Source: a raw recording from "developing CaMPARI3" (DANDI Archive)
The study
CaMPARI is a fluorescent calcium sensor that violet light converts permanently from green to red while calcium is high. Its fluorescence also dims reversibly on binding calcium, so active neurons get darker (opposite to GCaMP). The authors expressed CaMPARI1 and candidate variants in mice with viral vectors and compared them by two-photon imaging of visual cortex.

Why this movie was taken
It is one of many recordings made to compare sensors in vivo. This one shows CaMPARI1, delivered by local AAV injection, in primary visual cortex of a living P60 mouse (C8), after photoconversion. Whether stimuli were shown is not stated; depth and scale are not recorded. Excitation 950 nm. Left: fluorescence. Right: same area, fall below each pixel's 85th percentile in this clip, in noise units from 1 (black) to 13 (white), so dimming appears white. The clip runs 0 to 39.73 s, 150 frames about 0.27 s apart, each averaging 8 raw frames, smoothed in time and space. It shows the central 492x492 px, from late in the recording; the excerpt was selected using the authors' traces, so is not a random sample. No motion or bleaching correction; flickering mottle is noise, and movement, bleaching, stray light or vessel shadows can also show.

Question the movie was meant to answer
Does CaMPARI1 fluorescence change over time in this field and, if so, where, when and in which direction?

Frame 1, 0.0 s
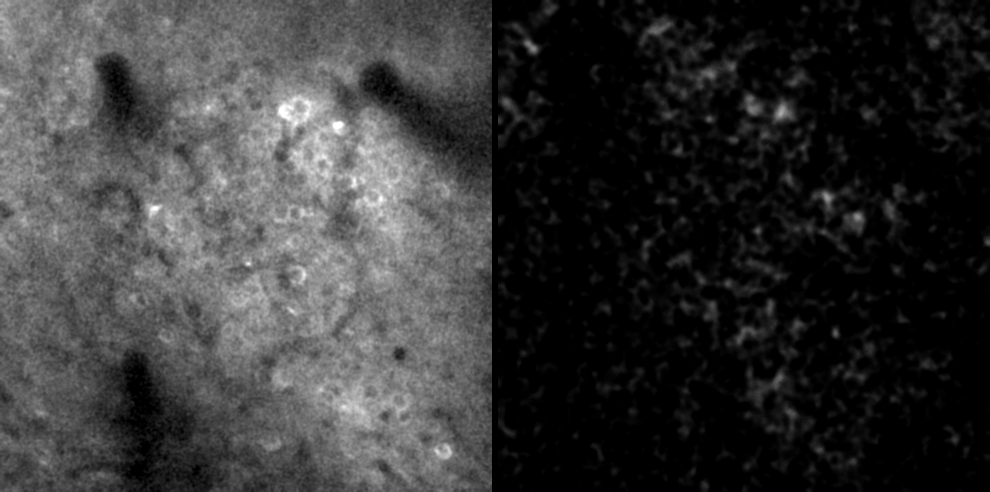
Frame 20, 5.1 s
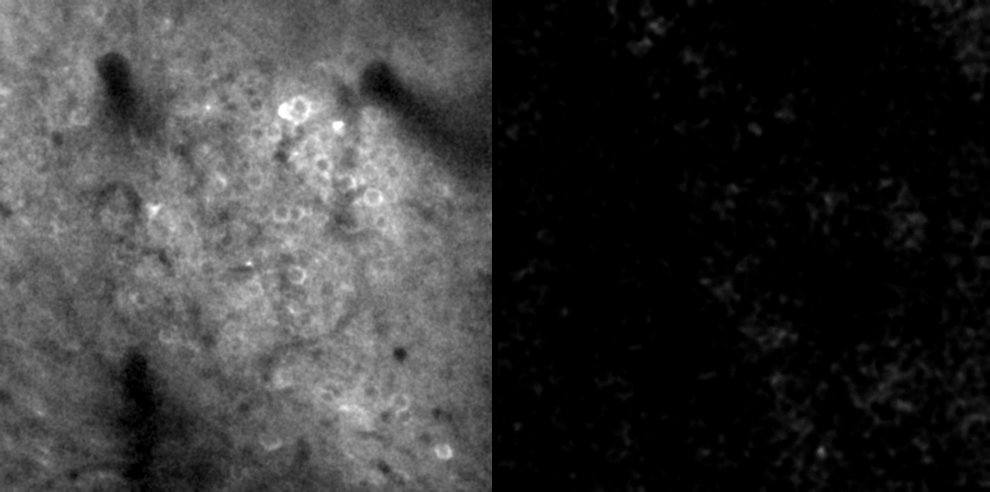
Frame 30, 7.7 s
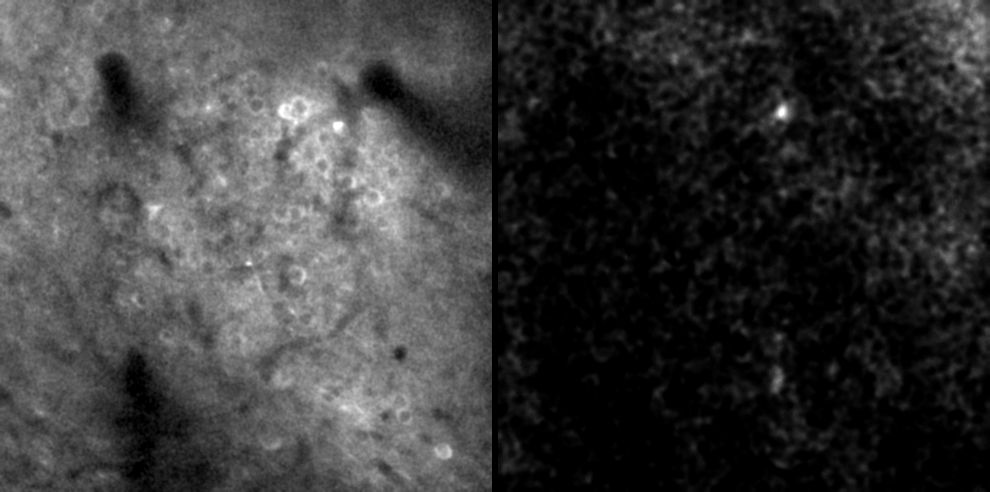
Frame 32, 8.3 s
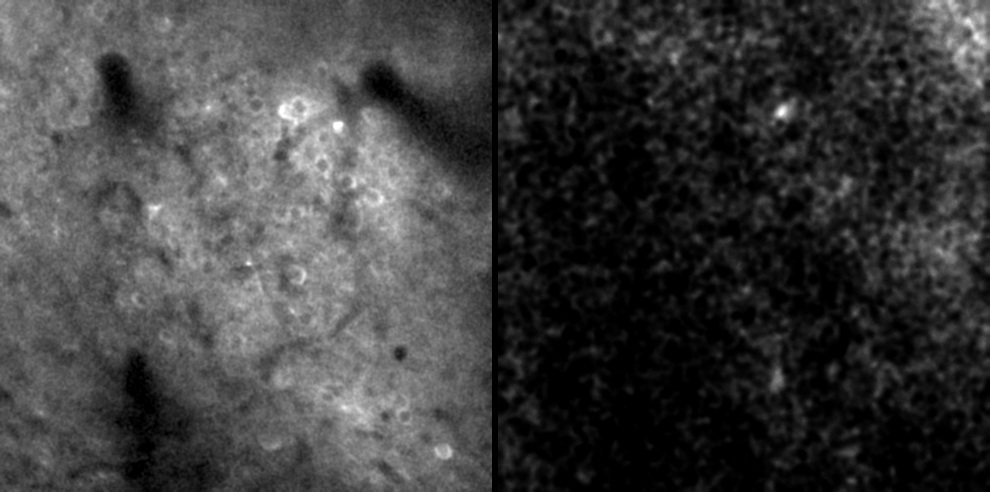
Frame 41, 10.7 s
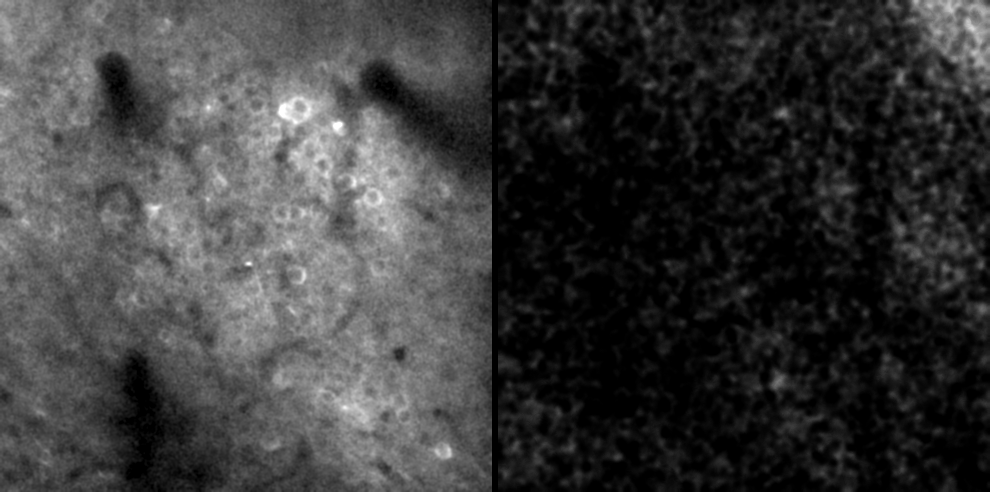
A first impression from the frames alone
One tightly synchronous multi-site event that does not recur as a group. Seen: at about 1.1 s at least five separated compact sites are dim together, and the pair is already modestly dim at 0 s. In later episodes the filled neuron dims without the partner or the punctum reaching that level. Inference: this could be a transient co-active ensemble receiving shared input. A brief displacement could also hit several sharp bright objects at once, although the gradual recovery over seconds makes a pure jerk less likely.

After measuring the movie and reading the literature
Five small brain spots dim together once
In one 40-second clip, five small spots in a mouse's visual cortex were darkest within about half a second of each other and then recovered, most likely an ordinary brief burst of shared nerve-cell activity, while the brightest cell beside them could not be shown to belong to the group.

Two tests the stronger claim needs could not be run: comparison with a z-stack, and a search for the same group in the full recording. The clip is 1,200 of 9,640 raw frames, so 'does not recur' means within 40 s.

What is seen: five of the six candidate sites, four of them firm, dim relative to their surround early in the clip. A soma-sized patch, a punctum and a structure at the top edge are darkest at frame 5, two others at frame 3. All five are low together in frames 3-6, at most three at any later time, and the event's pattern never returns above 0.35 of its size. Recovery to half takes about a second. The sites are already partly dim at frame 1, so the onset is not seen, and smoothing of 0.40 s means synchrony is known only to about half a second.

Ordinary artefacts fit poorly. Best local shift plus gain predicts at most 3% where 4-12% is seen. Away from the sites, none of 77 bright and none of 78 dark structures changes beyond 3 SD, and no site brightens. Small shifts do track later fluctuations at A and C, but explain under a third of the event. A very local axial deformation remains possible. Circular shifting gives equal co-activity in 0.1-1.1% of trials.

The filled neuron is the part that fails. Half of its dip is predicted by whole-field brightness and shift, it reaches the same score at frames 30-31 and its local minimum is at frame 29. Clipping in the left panel leaves its membership open rather than disproved.

Could processing have made this? Eight-frame averaging and smoothing blur timing and cannot create compact dips. The 85th-percentile display inflates bright objects such as B, so I used the left panel with local normalisation. The excerpt was chosen for a clear dip, so event frequency cannot be estimated.

A brief calcium rise in a few neurons or processes is the likeliest cause but is inferred; shared input is untested. Three of four other movies show multi-site dimming at p of about 0.05 or less, one of them borderline and only one surviving correction; the fourth does not. Reuse of the same sites there is inconsistent.

The nearest paper opened, PMC9871923, shows stimulus-evoked dimming of single V1 neurons with this sensor; transient co-active V1 groups are known from PMC8376248. What remains new is one unaveraged example, of low interest.

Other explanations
1. Chance overlap of independent transients (0.10). Against: p=0.001-0.011. For: one event, few sites, thresholds mine; shuffling ignores shared brain state.
2. Axial displacement (0.08). The decisive z-stack test cannot be run. Against: 0 of 77 bright and 0 of 78 dark structures away from the sites change beyond 3 SD; no brightenings. Weak against: image similarity stays 0.917-0.920, but a few sites would barely alter it, and it is lower (0.891) at the noisier frame 1. For: out-of-plane motion gives synchronous drops (PMC4338011). A very local deformation is not excluded.
3. In-plane movement (0.03). Against: shift within about 0.2 px; best local shift plus gain predicts -2.1, -3.1, -1.8, -0.4, -1.0% for A, C, D, E, F against -12.1, -10.9, -5.9, -4.4, -6.9%. For: in coarse blocks shifts up to about 0.5 px appear, noisy; adding shifts raises the fit to A and C outside the event from R2 0.36 to 0.60 and 0.22 to 0.56, so shifts do track small fluctuations there, yet explain only 3.2 of 11.0 and 2.9 of 9.7 in the event. For B prediction is -1.5 against -2.6%.
4. Blood-volume shadow, stray light, bleaching (0.02): against, compact sites and fast recovery. C lies beside a dark vessel-like band.
5. Clip-edge smoothing or frame averaging (0.02): frames 1-2 are noisier and some sites with minima at frame 1 are likely this; the peak at frames 3-5 survives dropping them.

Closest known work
Nearest: PMC9871923 (passages opened): CaMPARI1 and 2 in mouse V1, 950 nm, 30 frames/s, 512x512 px, lightly anesthetized and sedated; single neurons dim to gratings. Same sensor, area, sign and imaging. Differs: stimulus-locked tuning; no co-activity analysis in the passages read.
PMC8376248 (passages opened): co-active ensembles in awake mouse V1 with GCaMP6, circular-shift surrogates, stable and transient ensembles. Same kind of phenomenon and test; differs in sensor and in resting on repeated co-activity.
PMC4338011 (passages opened): spontaneous correlations in V1 rise under isoflurane; warns that movement gives synchronous drops. Synthetic dye.
PMC6202339 (passages opened): CaMPARI2; states CaMPARI1 unbinds calcium more slowly.
What is left as new: only a single-event, unaveraged instance of co-dimming with CaMPARI1.
Not opened: PMC6557841, PMC9197391.

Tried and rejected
In-plane movement for A, C, D, E, F: rejected as main cause. Saturation: none in A, D, E, F, under 1% in C, 55% in B. B as event member: unresolved. Fixed-size event-overlap detector: found no events in the main clip because the event is at its edge; not used, replaced by a template test. Same cells in rec_15977367: fine-scale correlation 0.10, not matched. My earlier wording that the sites 'share one onset' is withdrawn: the onset is not visible. Other weak sites G, H, I, J dip 6-8% raw early but are not claimed.

